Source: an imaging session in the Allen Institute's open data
# Inhibitory neurons in visual cortex keep reporting picture changes after the mouse stops answering

A mouse that earns water by licking when a picture changes caught nine changes in ten for a quarter of an hour, and then gradually gave up. By its score, it noticed almost nothing in the last 25 minutes. Its legs said otherwise: running steadily, it still often braked when the picture changed. The inhibitory neurons of its primary visual cortex marked those changes as clearly as the ones it had answered.

Giving up made little difference to these cells' visual responses, but other things made a great deal. Licking nearly erased their response to the next flash. Each picture held them at its own standing level, even while the screen was blank. And when the flashes finally stopped, the cells nearest the surface became more active than at any time in the task.

## The circuit and the task

Inhibitory interneurons regulate how strongly, and when, the excitatory cells of the cortex fire. Parvalbumin cells inhibit cell bodies, somatostatin cells inhibit dendrites, and VIP cells mainly inhibit other interneurons. Layer 1, just under the surface, holds further types that sit among fibres arriving from distant brain areas. Visual input from the thalamus arrives mostly deeper down.

In this male mouse, nearly four months old, interneurons of all classes carried the calcium indicator jGCaMP8s, so no cell can be assigned a type. The recording followed 594 of them for an hour, about nine times a second, at eight depths under one patch of cortex 0.4 mm across. There were 128 cells at 45–86 µm, roughly layer 1. Another 252 lay at 125–200 µm and 214 at 238–316 µm, roughly the upper and lower parts of layer 2/3. The first two groups are called the upper cells here. Signals are percentages of a cell's own recent brightness, with the glow of the surrounding inhibitory fibres removed.

The mouse was at the training stage that introduces natural pictures. One of eight pictures flashed for a quarter of a second, followed by half a second of grey, over and over. On 317 of 4,796 flashes the picture changed, and a lick within 0.75 s brought water. Licking too soon postponed the change. Seventeen of the changes came with free water and are not scored. No flash was ever left out. The mouse ran for 93% of the hour.

Repeated flashes excited 74% of the cells and suppressed 12%, and 88% responded differently to different pictures. The suppressed share is uncertain: it falls to about 1% if less of the surrounding glow is removed. Only 2–3% of cells gave no detectable response to flashes or changes, and most of those had signals barely above noise. There was no sign of a separate population of active cells that ignored the screen.

## Seeing a change and acting on it come apart

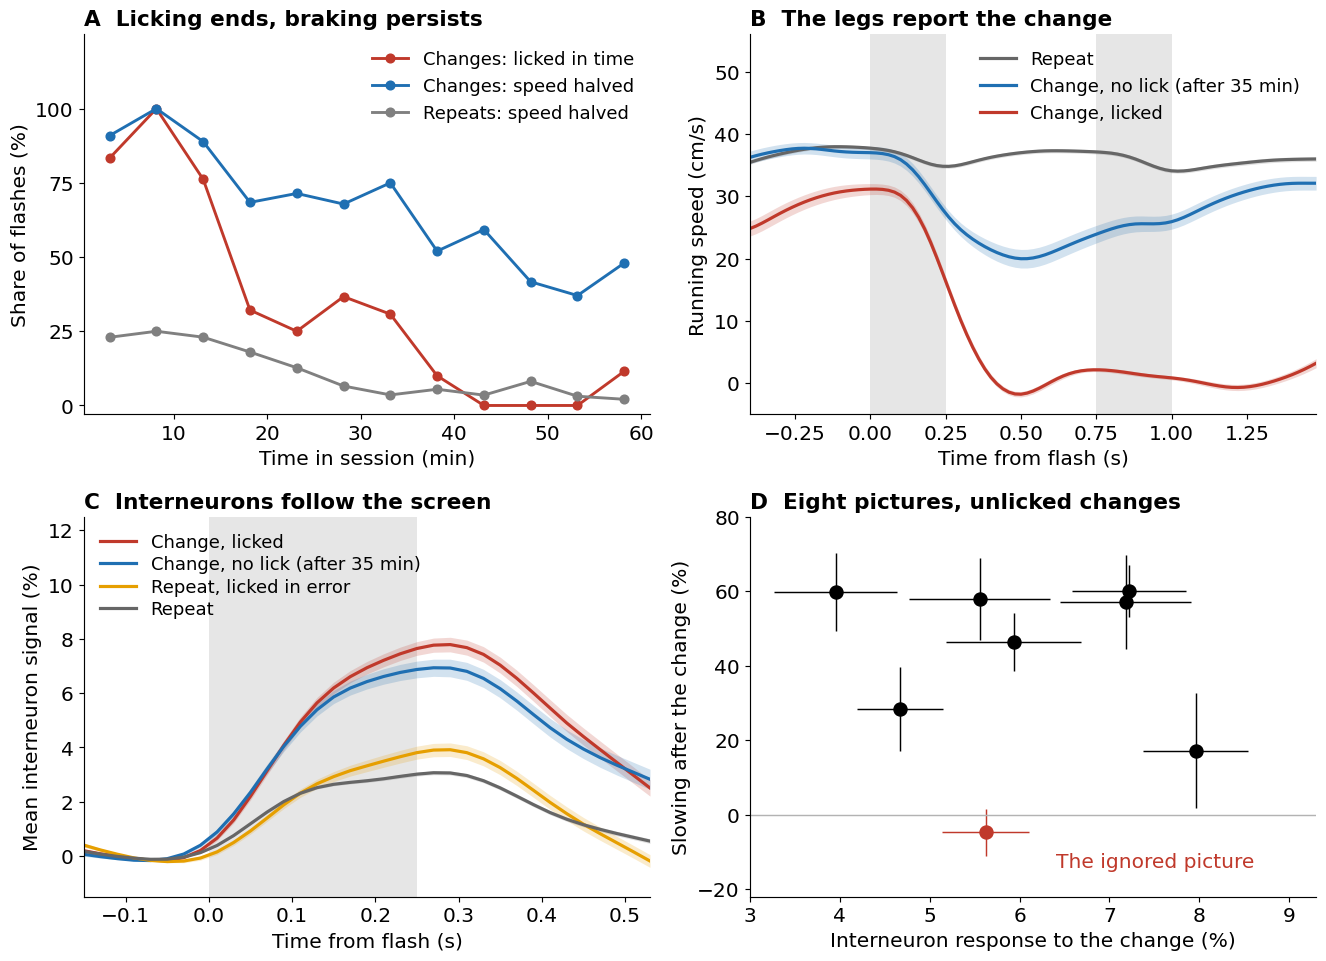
**1. The brake outlasts the lick.** The mouse licked in time for 44 of 49 changes in the first 15 minutes, when it also licked too soon 98 times. It managed 36 of 113 in the next 20 minutes, and 6 of 138 after that (panel A; grey bands in the other panels mark flashes). It had not grown sluggish. Its average speed rose from 21 to 31 cm/s.

The full response had two steps, a brake and then a lick. On successful trials the mouse had lost half its speed about 0.27 s after the change, both early and later in the session. The lick, however, slipped from 0.48 to 0.65 s before it disappeared. After minute 35, on 115 changes that drew no lick at all, speed still fell from 37 to 21 cm/s (panel B). It was at least halved on 41% of those changes, down from 90% of early changes but far above the 4% of late repeats. The mouse was not simply guessing when a change was due, because it ran straight through moments when a change could have come and did not.

Many late "misses" were therefore detected. The likeliest explanation is that thirst waned and the lick depended on it more than the brake did: six of the last twelve free drops drew no lick. The brake could be a trained habit or an orienting reflex.

**2. Interneurons at every depth signal the change early.** A new picture raised the average cell by 6.1%, against 2.6% for a repeat. In all, 405 cells (68%) responded more to a picture when it was new, and only 20 responded less. The boost was gone by the next flash. Changes evoked 3.4 times the repeat response in the shallowest group, 2.4 times in the middle group and 1.8 times in the deepest. Layer 1 cells owed their high ratio to weak responses to repeats. Their response to changes was not the largest, and equal numbers of cells from each depth told changes from repeats about equally well.

The difference appeared about 60 ms after the picture did, whereas braking began at about 150 ms. The first 150 ms of population activity was enough to tell a change from a repeat, with a score of 0.93 on a scale where 0.5 is chance and 1 is perfect. Braking therefore cannot have started the signal. Nor did the signal need an answer. Licked changes evoked 6.5% and scored 0.95, while the late misses evoked 6.1% and scored 0.93 (panel C).

The probable mechanism is adaptation. Synapses carrying the repeated picture weaken, and a new picture arrives through rested ones. A model built on such synaptic depression matches both cortical responses and the errors mice make in this task (Hu et al., 2021, PLoS Computational Biology). Adaptation needs no motivation. It could accumulate at each synapse on the way to layer 1, or the ratios could reflect the different cell types at each depth.

**3. Just before the mouse acts, the interneurons say little about what it will do.** Between minutes 15 and 35, when hits and misses were mixed, their activity before a change did not predict the outcome (0.54 on the same scale, within chance). Their response to the change was slightly larger on hits, but not reliably so once picture and running speed were allowed for. Before 107 mistaken licks to a repeated picture, the population moved only about a tenth of the way from its repeat pattern towards its change pattern. That was not reliably more than on unlicked repeats of the same picture at the same stage of the session. The cells did not register anything like a full change that was not there.

The pictures differed greatly in their hold on the mouse. Late in the session, some slowed it by 60% and one did not slow it at all. The pictures that drew the most braking also drew the most licks (correlation 0.87 across the eight). Braking did not follow the size of the interneurons' response (−0.07; panel D). The excess of that response over repeats did better (about 0.4 with braking and 0.55 with licking), but eight pictures are too few to be sure.

One picture was all but ignored. It drew timely licks on 2 of 6 early changes and on none of the 31 that followed. Its excess response was the second smallest, yet the interneurons still distinguished its arrival from its repetition with a score of 0.95. The information was present in visual cortex, though perhaps too weakly to prompt action. Alternatively, at this stage of training, downstream circuits may have learned to act on some pictures better than on others.

## Licking briefly blunts the response to the screen

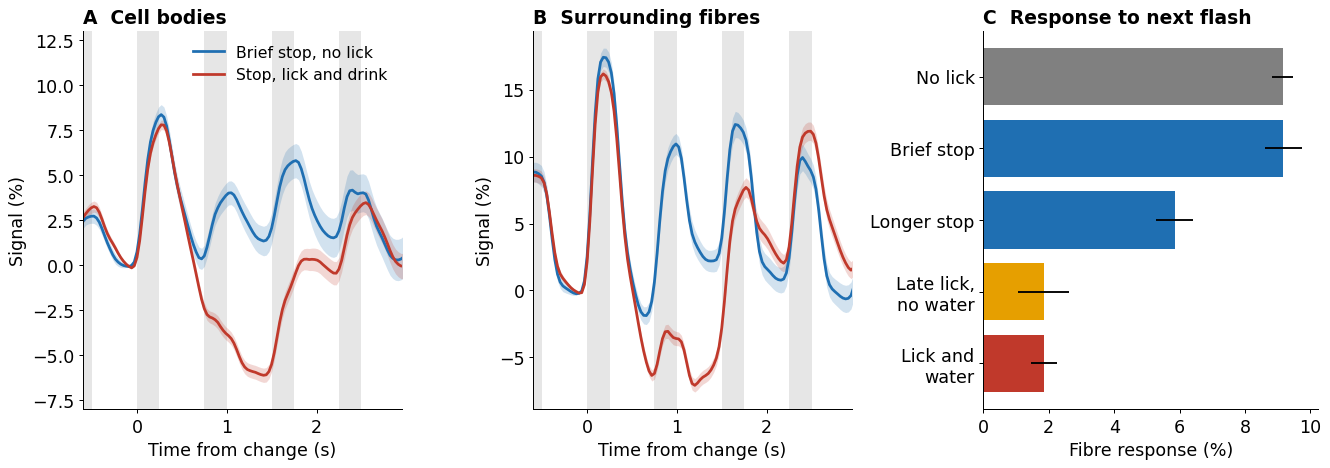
**4. The flash that arrives during licking is almost lost.** About a second after a rewarded change, the average interneuron was 6% below its earlier level, a fall as large as the change response itself. The population fell on 84 of 86 rewarded trials. In all, 390 cells (66%) dropped and only 24 rose. The next flash left no visible bump in the average cell body (panel A). In the surrounding fibres, which follow flashes more sharply, its bump above the level on either side shrank from 9.2% to 1.9% (panel B). The cells' response to that flash identified the picture on 51% of trials, compared with 95% after unlicked changes and 12.5% by chance. One flash later it was back to 88%.

Running is known to raise the activity of all three main interneuron classes during visual stimulation (Pakan et al., 2016, eLife), so stopping is the obvious suspect. It explains only part of the loss (panel C). Brief stops without a lick left the next fibre response intact. Stops that lasted through the next flash reduced it to 5.8%. Licks that came too late to earn water reduced it to 1.8%, and other dry licks that overlapped a flash reduced it to 3–4%. The late licks lowered the overall level by only about 1%. The lost flash therefore goes with the act of licking, while the deeper trough goes with staying still to drink.

Reward activates most VIP cells across the cortex during early learning of an auditory task (Szadai et al., 2022, eLife), but no widespread activation appeared in this mixed population while the mouse drank. Many interneurons pool local excitation, so their dip probably reflects a brief loss of drive to the whole area. A shift in focus would hardly remove a visual response from the diffuse fibre glow. The cause could still be as simple as the mouse narrowing or moving its eyes while it licks, and eye measurements were not available.

## Each picture sets a standing level of activity

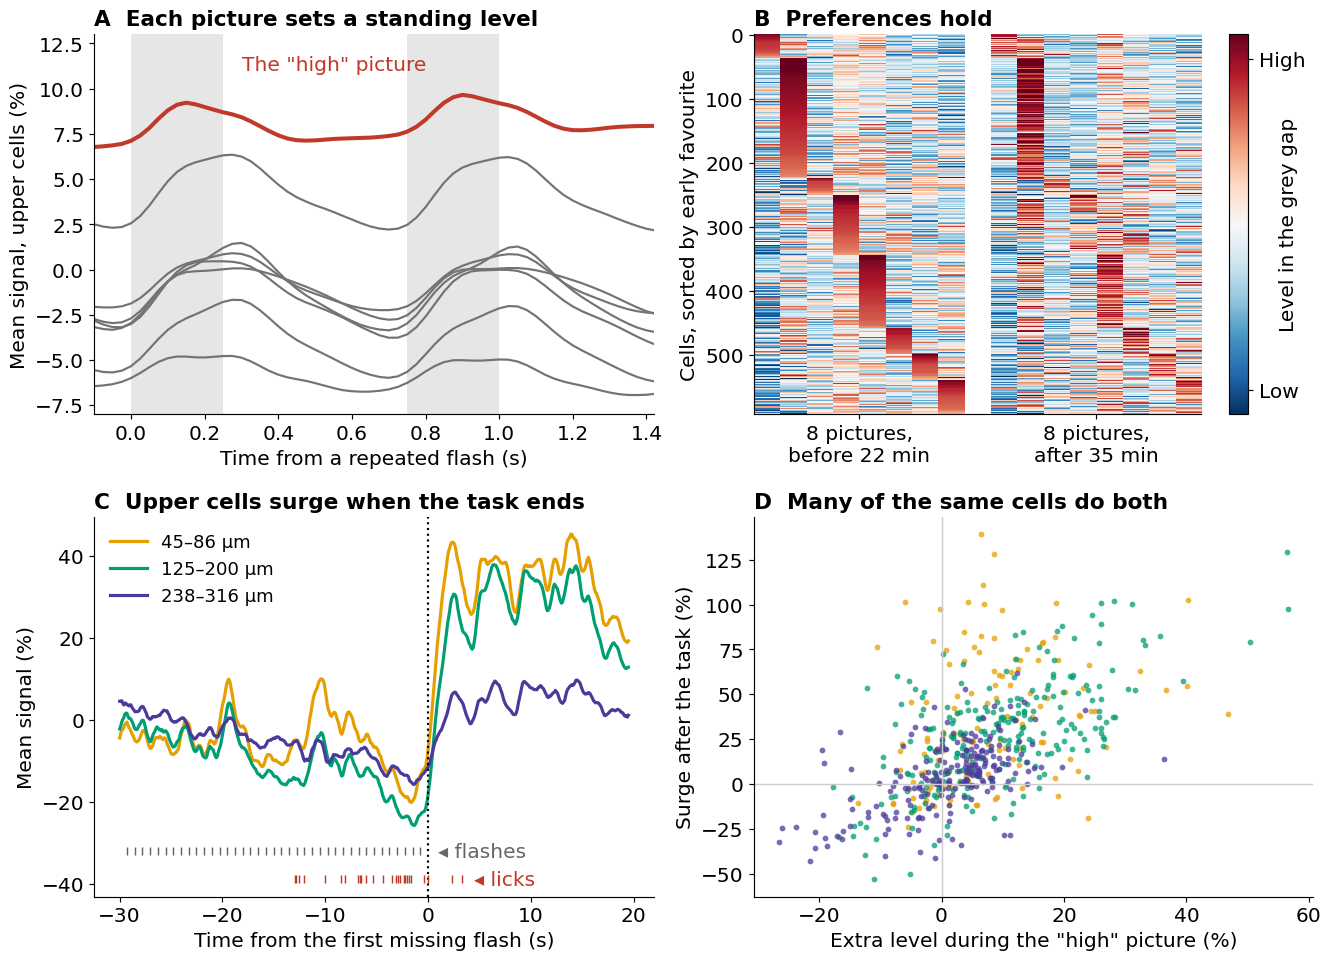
**5. The picture can be read from the blank screen.** The response to each flash was a ripple on something larger (panel A). In the grey gaps, the typical cell's level differed by 20% between its best and worst pictures. That is about four times its 4.6% response to a flash of its best picture. A single snapshot of the population at the end of a gap identified the current picture 99% of the time, even when the patterns were taken from the first 22 minutes and tested after minute 35. Running cannot readily account for this, since average speed during the eight pictures differed only from 29 to 34 cm/s.

The level lagged behind the screen. After the first flash of a new picture, the gap still indicated the old picture 81% of the time. After the third flash, it indicated the new one 92% of the time. Calcium accumulating in cell bodies could produce this lag, so it is not evidence of a memory held in continued firing.

The level was not simply proportional to the flash response, however. The picture with the highest standing level evoked the smallest rise in the fibres at each repeat, though partly because they started high: they peaked about as high as for most other pictures. This "high" picture was the favourite of 231 cells (39%). It held the upper cells 7% above their average, while the other pictures held them between 6% below and 2% above. Even when new it was the second weakest at driving the fibres. VIP cells are known to favour weak stimuli (Millman et al., 2020, eLife), and such a picture might release them from inhibition by other interneurons. Weakness alone is not enough, though, because the weakest new picture went on to produce the lowest level of all. Pictures might also differ in their effect on gaze or pupil size.

**6. Preferences survive the loss of interest, with one exception.** A cell's profile of standing levels across the eight pictures was much the same before minute 22 and after minute 35 (panel B). The median correlation was 0.82, against 0.15 between different cells. The same picture stayed on top in 57% of cells, where chance would give 20%. Preferences in the brief flash response were noisier, but they agreed about as well between early and late trials (0.62) as between two sets of early trials (0.64). Fixed connections from each cell's excitatory neighbours would give this kind of stability.

One picture did lose its following. Of the 94 cells that favoured it early, only 20 still did late. Its level in the upper cells slid from 3–4% above average in the first ten minutes to about 4–6% below in the second half. No other picture's average level shifted reliably. Habituation to that picture or a slow shift of gaze could each be responsible.

**7. The upper cells surge when the flashes stop.** The end of the task was the first break in the rhythm for an hour. Within about two seconds the upper cells rose steeply, and they were still raised when the recording ended 20 seconds later (panel C). Over ten seconds the shallowest group averaged 35% above its usual level, the middle group 27% and the deepest only 4% (13% with the surrounding glow left in). One hundred cells exceeded every ten-second stretch they had produced during the task.

The mouse set off from a near standstill just then, but the shallowest cells were as high in the first seconds, at 7 cm/s, as later at 43 cm/s. It had also been licking, but about a hundred other licking bouts were followed by no rebound on average, and by 12–16% at most. Grey alone is an unlikely cause, because the last ten blank seconds before the task left the three groups within about 3% of their usual levels. The upper cells were, however, briefly raised by 19–29% as the recording began, so missing flashes may not be the only trigger.

The cells that surged tended to be those lifted by the "high" picture (correlation 0.58; panel D). Even more, they were the cells that rose and fell together over seconds throughout the task (0.79), in a fluctuation almost unrelated to running speed. Surge size had little to do with a cell's change response (0.16). The upper layers thus seem to hold a loose ensemble with a shared slow input, distinct from the fast change signal.

VIP cells ramp up when an expected flash is omitted (Garrett et al., 2020, eLife), and several interneuron types that are active in alert states send axons into layer 1 (Bugeon et al., 2022, Nature). An arousal signal reaching VIP and layer 1 cells is therefore a plausible cause. This was a single event, however, and anything else that happened in the rig at that moment could have contributed.

## An unexplained brightening at depth

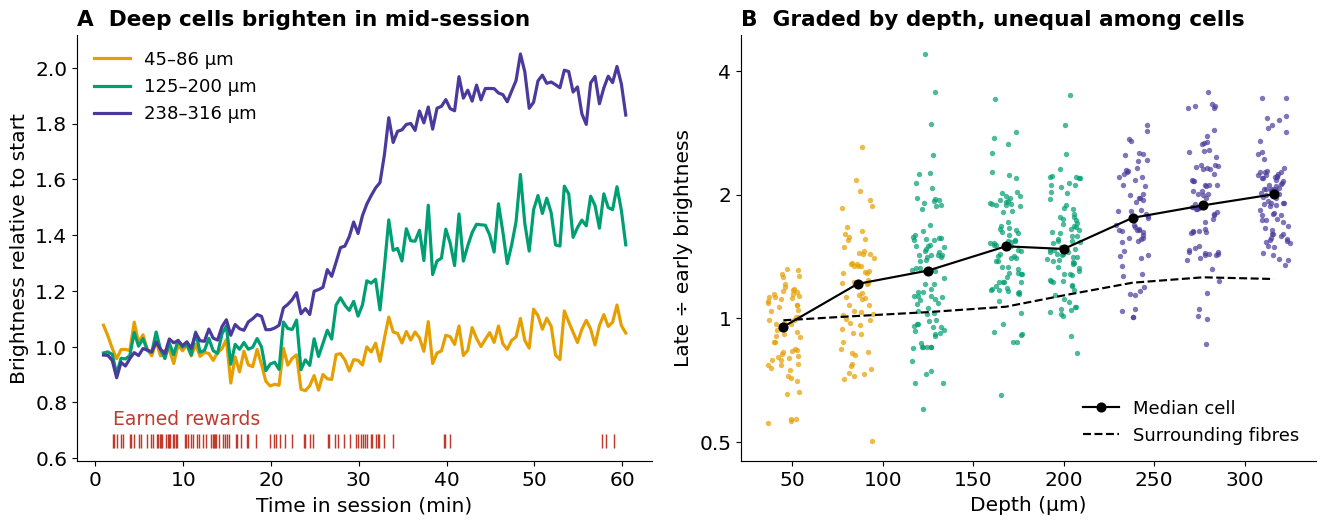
**8. Deep cells nearly doubled in brightness in mid-session.** Between the first quarter of an hour and minutes 35–55, the median cell brightened 1.04-fold in the shallowest group, 1.42-fold in the middle group and 1.90-fold in the deepest (1.5-fold with the surrounding glow left in). Of the 214 deep cells, 212 brightened. The rise was S-shaped and half complete at about minute 30. The fibres around the deep cells gained only 1.24-fold.

It is tempting to read this as inhibition building up as the mouse lost interest, but the timing fits only partly. The steepest part came as regular licking ended. Yet performance had already collapsed about 15 minutes earlier, and a brief return to licking near the end reversed nothing. Faster running does not explain it, since the ratio was 1.92 at matched speeds. The focus moved by 3 µm or less in the six planes where it could be checked.

Two explanations remain. The deep cells' flash responses also grew, about 1.5-fold, and the brightening increased smoothly with depth, as would happen if the optical path to deep cells had improved. On the other hand, cells within a single plane changed by anything from 0.6-fold to 4.4-fold, which suggests something in the cells themselves, such as their firing rate or calcium handling. This session cannot decide between the two. The earlier findings are measured against each cell's recent brightness, so "unchanged" there means unchanged in proportion.

## What this session suggests

In this one mouse, the interneurons of the upper visual cortex carried a fast signal that the picture had changed and a slow, stable pattern showing which picture was being repeated. Both survived the animal's loss of interest, and the fast signal said little about what it would do next. The failures to respond most likely arose further along the path from seeing to acting, where a change could still slow the legs but no longer brought out the tongue.

